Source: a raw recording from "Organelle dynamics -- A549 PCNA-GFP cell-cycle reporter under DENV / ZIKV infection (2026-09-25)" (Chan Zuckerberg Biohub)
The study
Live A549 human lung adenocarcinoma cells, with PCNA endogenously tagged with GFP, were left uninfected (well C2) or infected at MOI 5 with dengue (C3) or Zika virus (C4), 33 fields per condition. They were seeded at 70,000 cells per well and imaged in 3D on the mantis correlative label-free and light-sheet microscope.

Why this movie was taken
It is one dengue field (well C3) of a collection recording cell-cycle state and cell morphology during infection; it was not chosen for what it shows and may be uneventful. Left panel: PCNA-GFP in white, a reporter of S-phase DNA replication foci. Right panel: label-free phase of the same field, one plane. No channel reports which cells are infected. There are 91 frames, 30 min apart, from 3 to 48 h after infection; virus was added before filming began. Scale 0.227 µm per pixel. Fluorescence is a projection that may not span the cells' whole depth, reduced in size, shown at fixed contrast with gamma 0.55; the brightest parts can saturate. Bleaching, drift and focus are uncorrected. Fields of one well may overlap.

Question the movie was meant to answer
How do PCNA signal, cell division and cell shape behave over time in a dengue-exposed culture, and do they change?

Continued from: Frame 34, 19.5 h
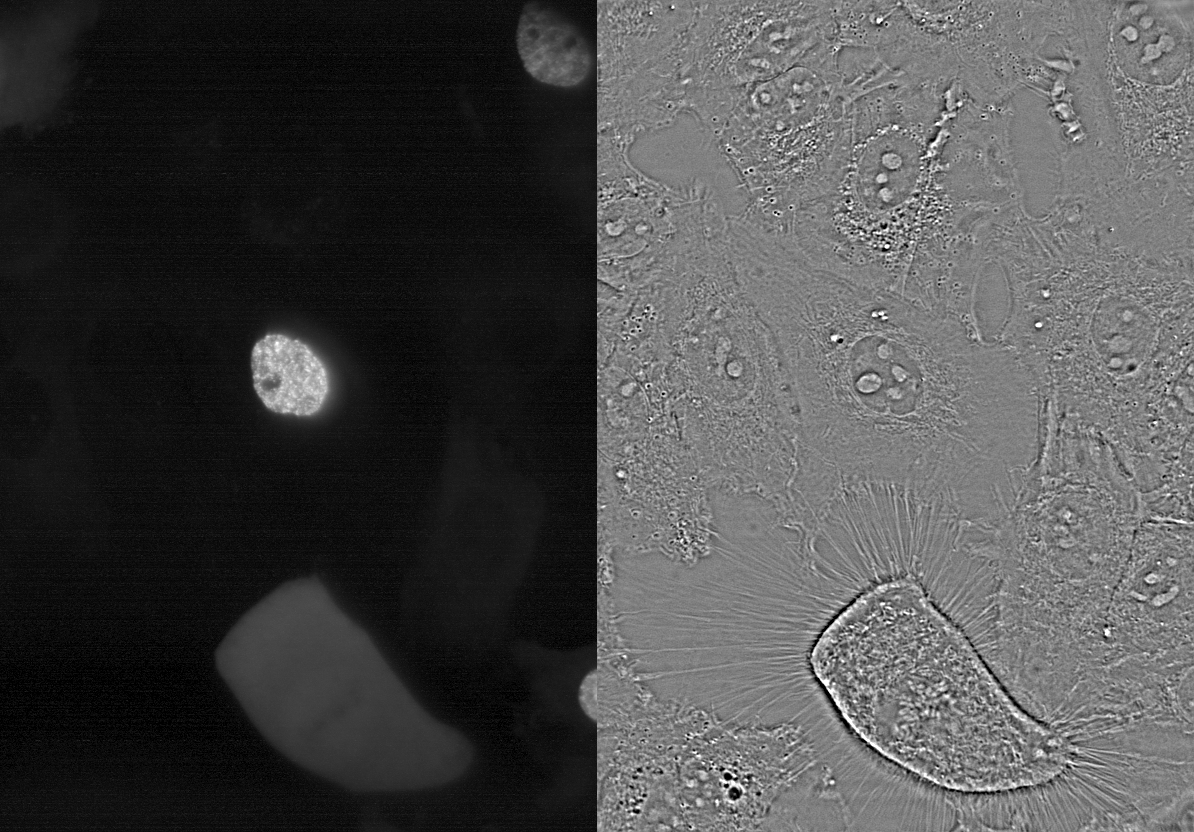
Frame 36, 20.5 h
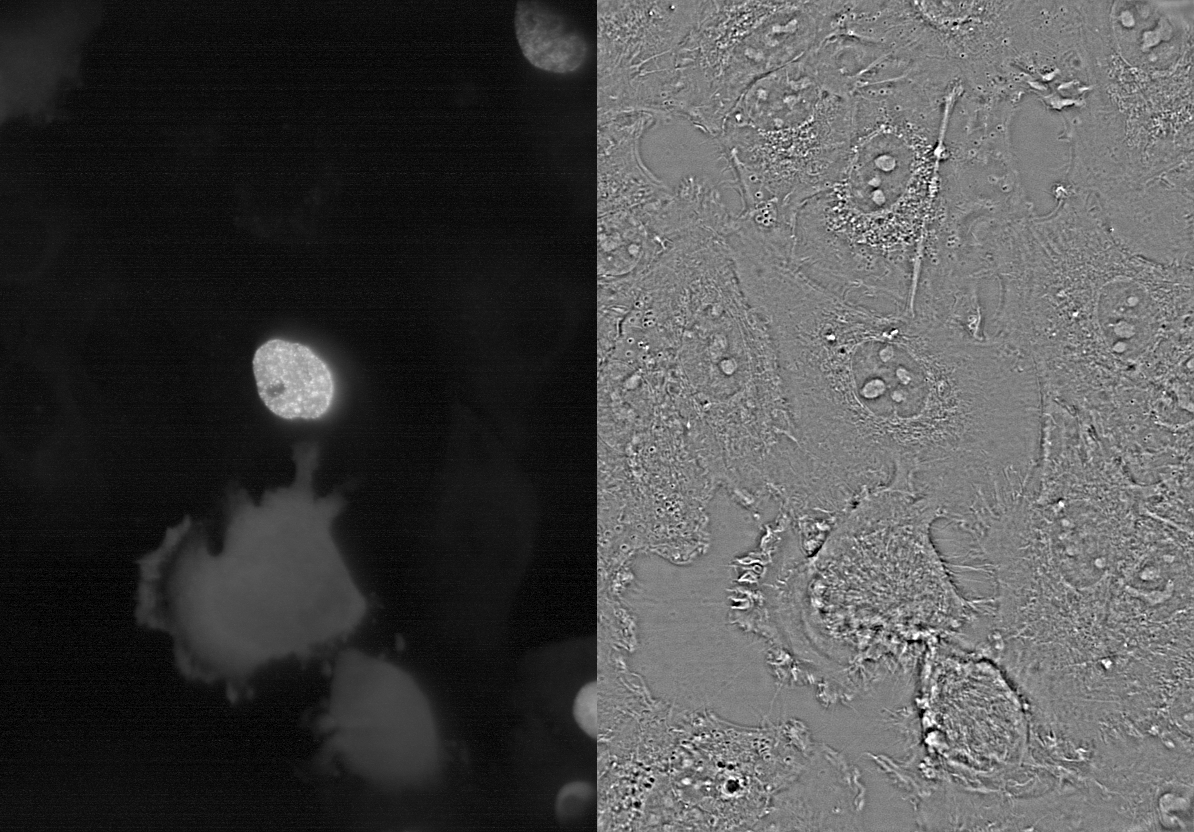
The large flat cell completes mitosis, and PCNA shows the division directly. By 20 h it is a sphere, as cortical actomyosin tension and internal pressure would produce, and a sharper dark bar crosses its PCNA: almost certainly chromosomes aligned at the metaphase plate, excluding the protein. By 20.5 h two cells lie on opposite sides of where that plate stood, as expected if the spindle pulled the chromatids apart perpendicular to it and a contractile ring split the cell. Envelope breakdown to division took about 0.5–1.5 h, so no prolonged mitotic arrest is evident.

Both daughters are already reattaching. The upper one has spread further, with ruffles at its open edge, probably driven by actin assembly, and a process extending toward the spindly cell. Their PCNA remains cell-wide, so nuclear import has not visibly rebuilt the nuclear pool.

The spindly cell stays in S phase, but by 20.5 h its foci stand out less from a brighter nucleoplasmic background, as when more PCNA is unbound or the focus shifts. If the divided cell was infected, the virus did not prevent division.

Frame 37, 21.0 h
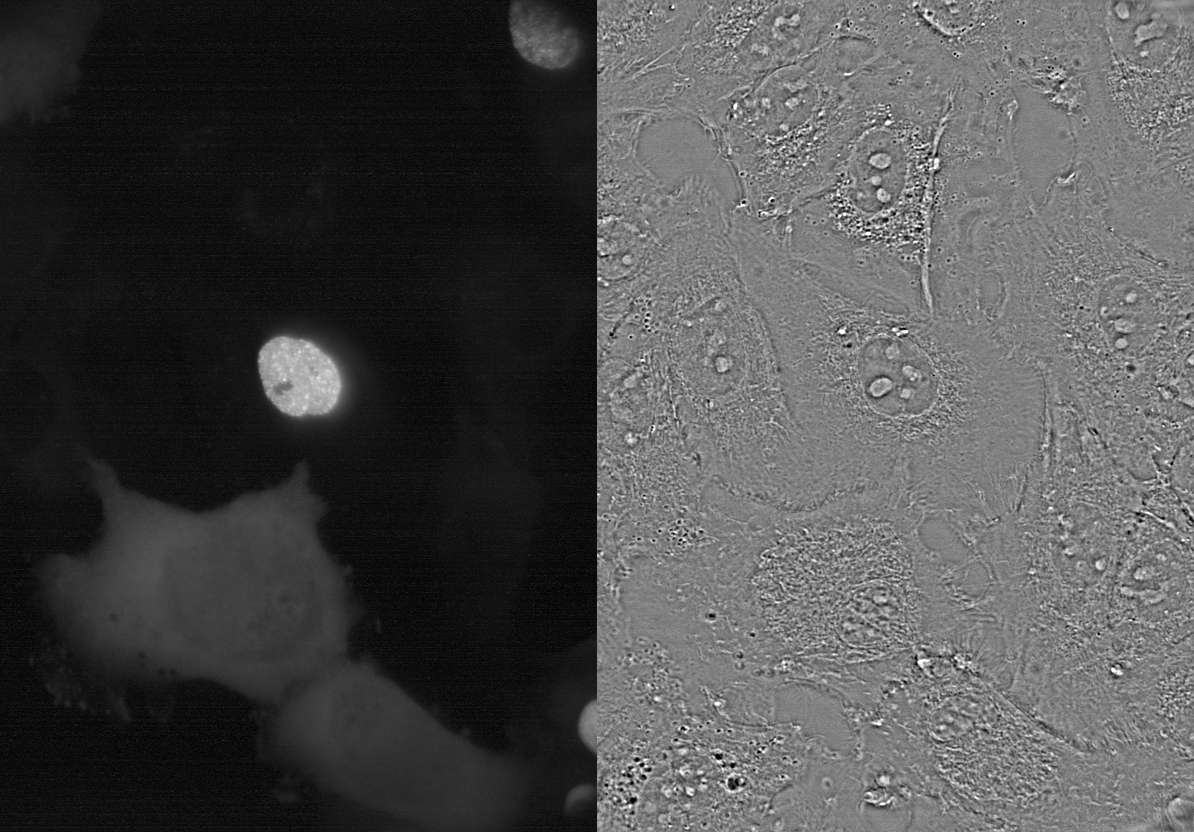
Both daughters are leaving mitosis: they flatten onto the substrate while their nuclei begin to re-form. The upper daughter's ruffled edge has given way to a broad, thin sheet with tapered processes, and the lower one has stretched away from its sister, though the two still touch. In the upper daughter a broad, slightly PCNA-poor zone matches granular material in phase, so it is mostly organelle-rich cytoplasm, which leaves little room for soluble protein. Small darker spots at the end nearest its sister probably mark compact chromatin or new nucleoli in a small nucleus. This suggests that the chromosomes are only starting to decondense, as is known for telophase to early G1.

PCNA lags behind this rebuilding: no nuclear enrichment is visible, so import through the new envelope has not yet concentrated the protein. The dimmer signal overall probably reflects thinner cells rather than PCNA loss.

The spindly cell remains in S phase, about 8 h after entry, with fine foci throughout its nucleus on a brighter background. Nothing here marks a dengue effect.

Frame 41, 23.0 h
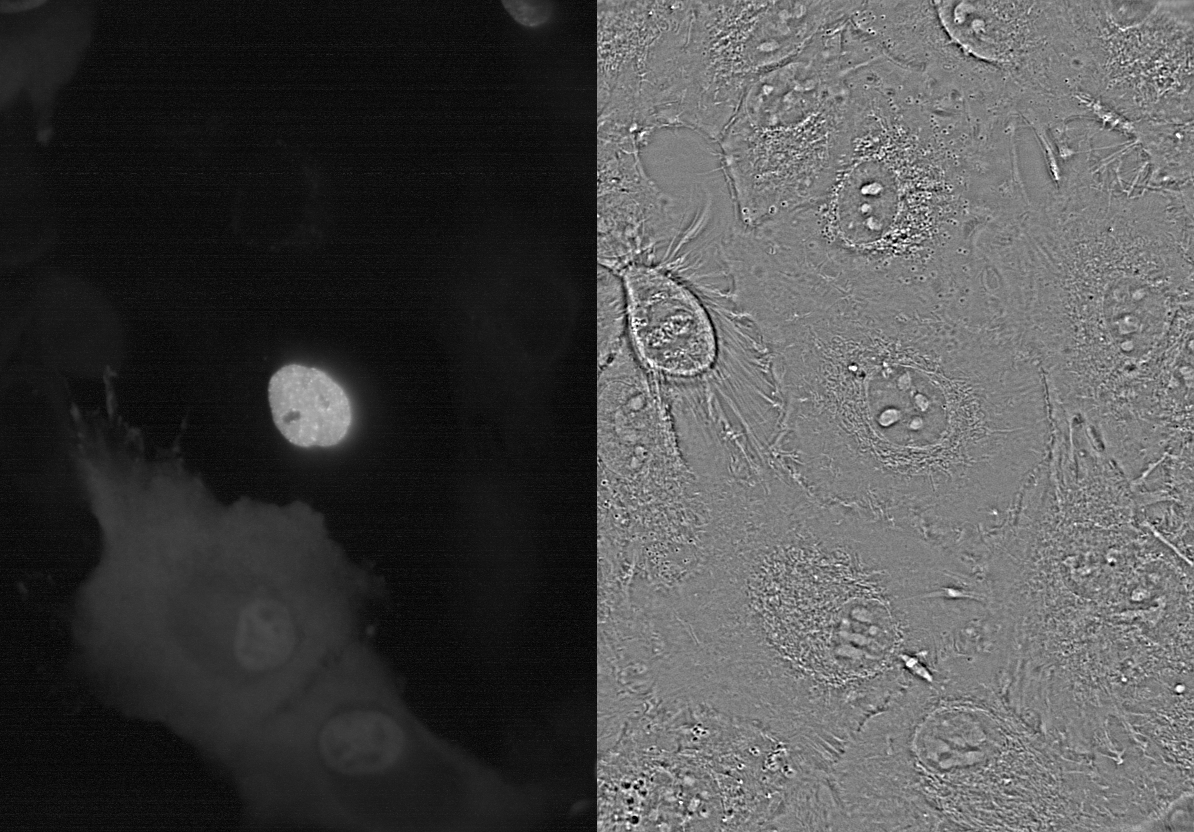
Both daughters are entering G1 and rebuilding their nuclear PCNA pool nearly in step. At 21.5 h each small nucleus barely stands out from its surroundings; by 22 h PCNA is gathering inside, and by 23 h it is clearly enriched, without replication foci and excluded from nucleoli that now look larger and well formed. Import through the new envelope thus becomes evident roughly 1.5–2.5 h after division. The PCNA-poor, organelle-rich zone beside the upper nucleus fades as the cell flattens. A compact body persists at the daughters' contact, perhaps a midbody remnant.

The spindly cell remains in S phase, about 10 h after entry, with less distinct foci that could reflect changing replication sites or focus.

A flat, PCNA-dim cell at the left is probably entering mitosis. Its nucleoli fade between 21.5 and 22.5 h while it is still spread, as when nucleolar transcription stops in prophase, and by 23 h it has rounded up smoothly, leaving radial retraction fibres. That order favours mitosis over detachment or death.

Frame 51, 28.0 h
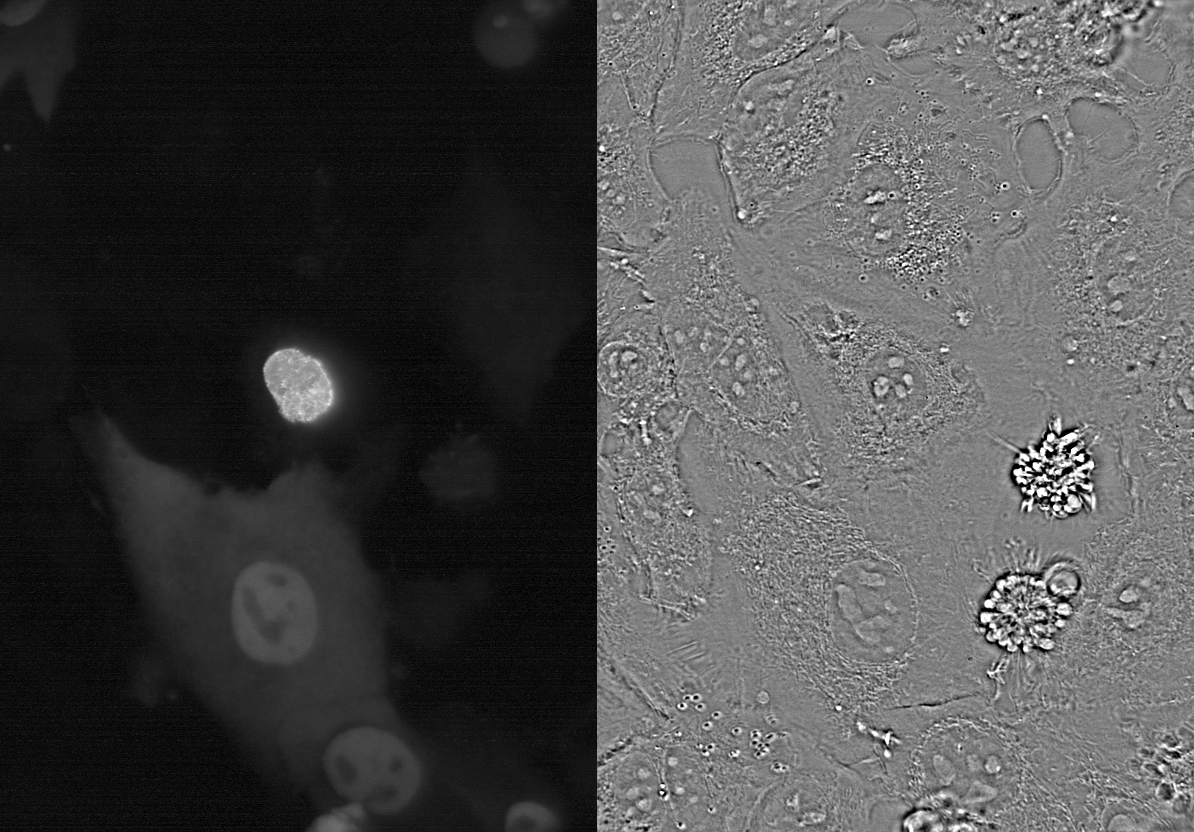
Cells begin to die while others still divide. At the upper edge, where the upper cell's nucleus was last seen, a condensed cell with bright, clumped PCNA appears by 25.5–26 h and swells into a dim, PCNA-filled sphere by 28 h; it may be that cell. On the right, a PCNA-dim pair joined at 24.5 h, as in cytokinesis, has spread by 25 h, but one sister collapses into blebs by 26.5 h and the other by 28 h. A PCNA-bright cell at the lower edge condenses and fragments by 27.5–28 h. Caspase-driven contraction would explain the blebbing. Elsewhere, dengue-infected A549 cells still looked like uninfected ones at 28 h (PMC3966871), with death prominent by 48 h (PMC3817122), so timing alone does not implicate the virus.

The left-hand rounded cell has become two adjacent daughters by 24 h, and a neighbour rounds at 26.5 h and is two cells by 27 h.

The spindly cell is still replicating after about 15 h. Its foci sharpen at 25.5 h, blur at 26 h, then return along the nuclear edge; by 28 h cell and nucleus have contracted. The tracked daughters' nuclei show no foci, and the upper one has doubled in area, consistent with G1.

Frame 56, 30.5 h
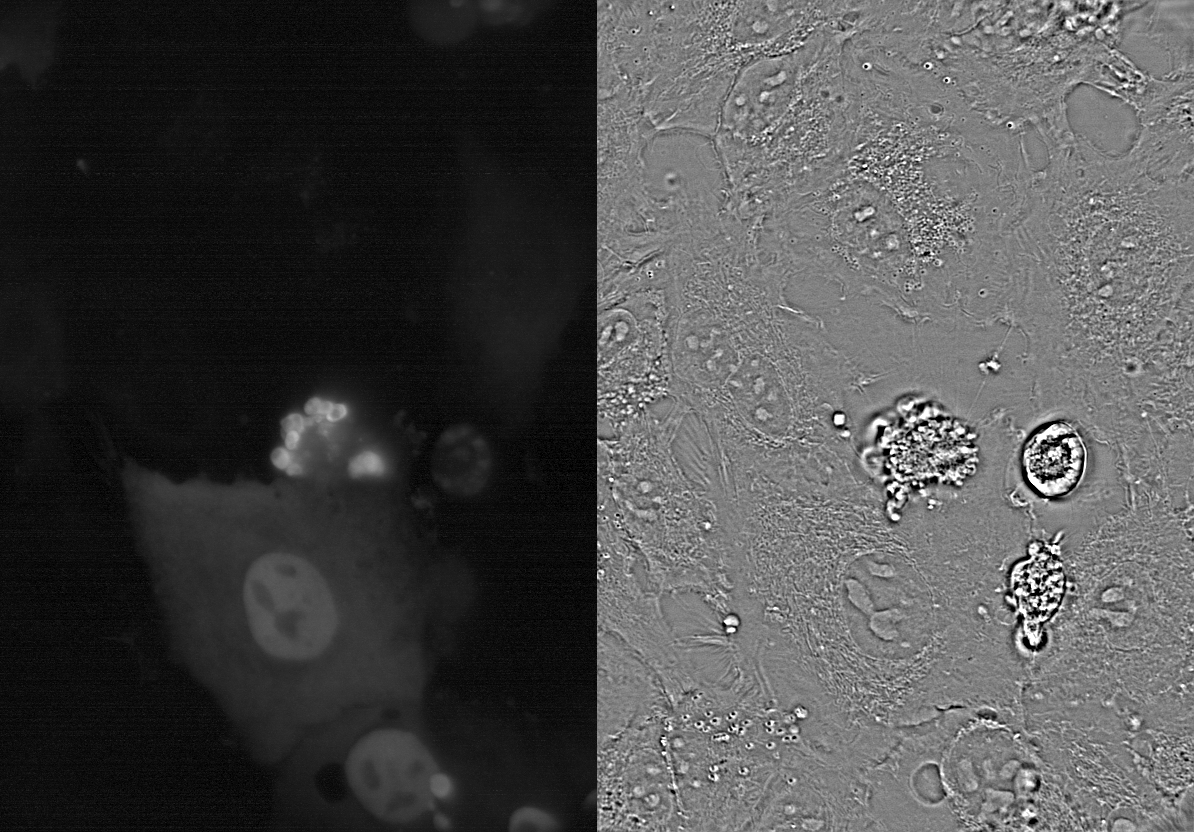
The spindly cell stops replicating its DNA and then dies, in an order that suggests apoptosis. Its PCNA still marks fine foci and a rim at 28.5 h but is smooth by 29 h. The large flat cell also lost its foci within half an hour, so the speed is not unusual; what differs is that no separate, late-S foci came first. Abrupt replication shutdown therefore fits better than normal completion, though a brief late S could fall between frames. Early caspase activity could do this; in other systems caspases cleave the clamp loader.

The cell stays flat through 29.5 h. By 30 h it is blebbing on retraction fibres and its nucleus has shrunk from about 230 to 155 µm²; by 30.5 h PCNA is split among separate, partly ring-like bodies, as in nuclear and cellular fragmentation. Its contraction at 28 h may have been an early sign.

Neither contracted sister recovers: one becomes a smooth-edged remnant, the other shrinks. Death without a preceding division weakens faulty mitosis as a shared cause. The tracked daughters stay free of foci, but from 28.5 h the lower one carries a large PCNA-free vacuole pressed against its nucleus, an early sign of stress, which is shrinking by 30.5 h.

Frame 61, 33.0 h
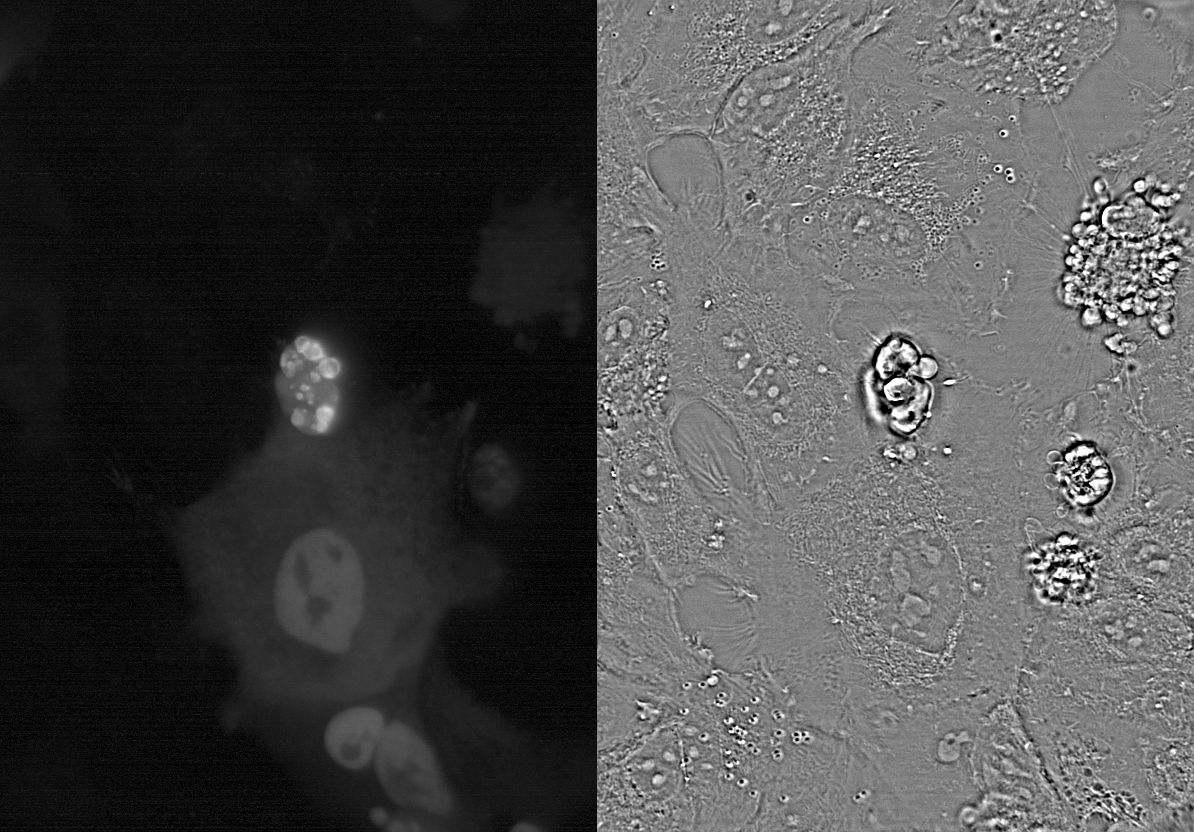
Death and division now occur side by side. The large, granular, PCNA-dim cell near the right edge stays flat through 32.5 h, then by 33 h is a cluster of blebs on radial retraction fibres. Abrupt actomyosin contraction would do this; mitotic rounding usually gives a smoother cell. Just that smoother form appears below it: another PCNA-dim cell at the right edge has contracted on retraction fibres by 31.5 h with a plate-like band inside, probably aligned chromosomes, and is flat again by 32 h; two nuclei lie there by 32.5 h. So mitosis still completes in this culture. Deaths are accumulating at a stage compatible with dengue, but light stress remains possible.

The spindly cell's remains shrink into a few compact bodies that still hold bright PCNA, so much of the protein remains enclosed. The upper tracked daughter extends into the space beside them, its PCNA still smooth, as in G1.

In the lower daughter the vacuole disappears around 31 h, and at the same place a smooth PCNA-filled body grows beside the nucleus until two bodies lie side by side. Nuclear lobulation fits best. No foci suggest replication; the small bright fragments nearby are probably remains of the neighbour that died at the lower edge.

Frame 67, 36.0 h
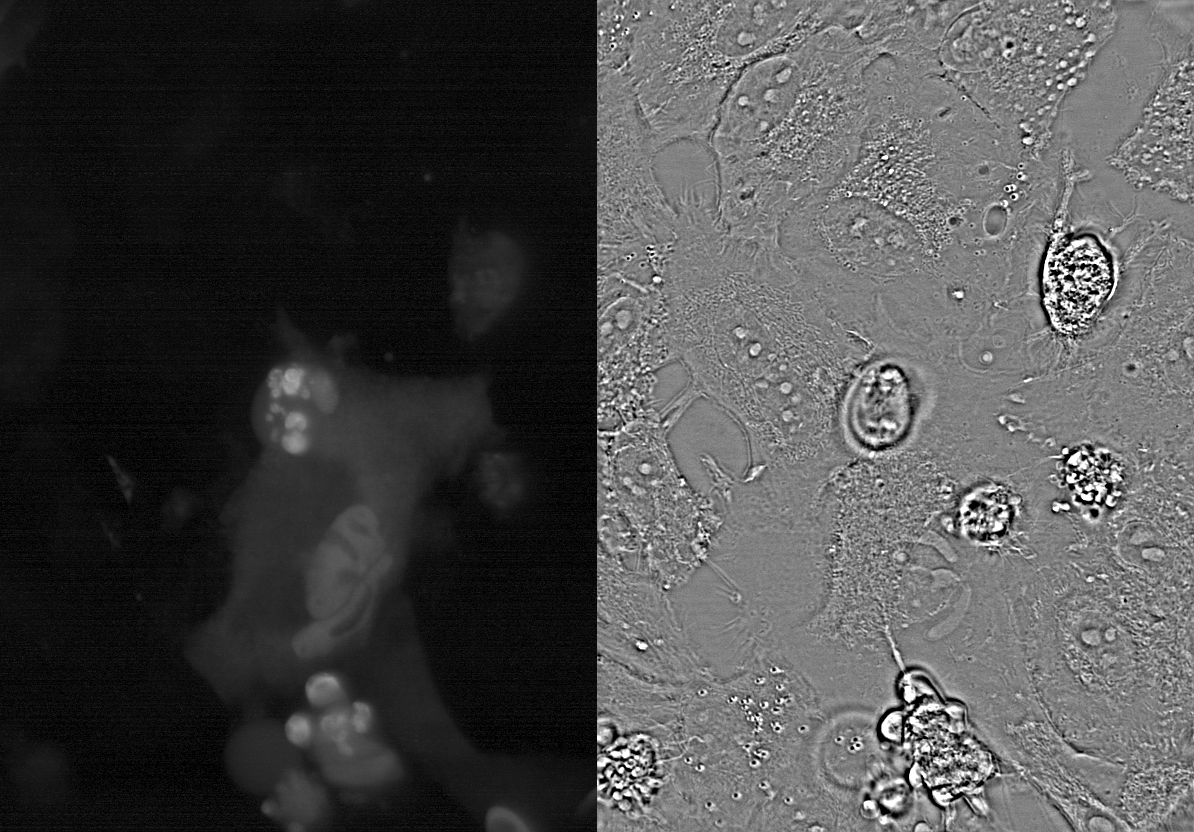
Cell death is spreading, and the surviving tracked daughter now shows the nuclear change that preceded its sister's death. The lower daughter, with the two-lobed nucleus, collapses into blebs by 33.5 h, its PCNA split among separate bodies as in apoptosis; a PCNA-dim cell at the lower left contracts and blebs in the same interval.

The upper daughter stays flat, but clusters of PCNA-excluding spaces appear beside its nucleus and near its edges by 34.5 h, probably fluid-filled vacuoles, and fade by 36 h. By 35 h its nucleus pushes out a lobe beside them, and by 36 h it is deeply folded. Vacuoles first and a lobe second repeats the sister's order, which strengthens the lobulation reading there. Cytoskeletal forces or a weakened lamina could deform the nucleus; in Zika infection, perinuclear viral factories indent nuclei, but no marker shows that here. PCNA remains free of foci about 15 h after division.

Clear balloons now surround the spindly cell's remains and adjoin the lower corpse, suggesting osmotic swelling toward secondary necrosis. Dengue fits the timing, but cannot be confirmed.

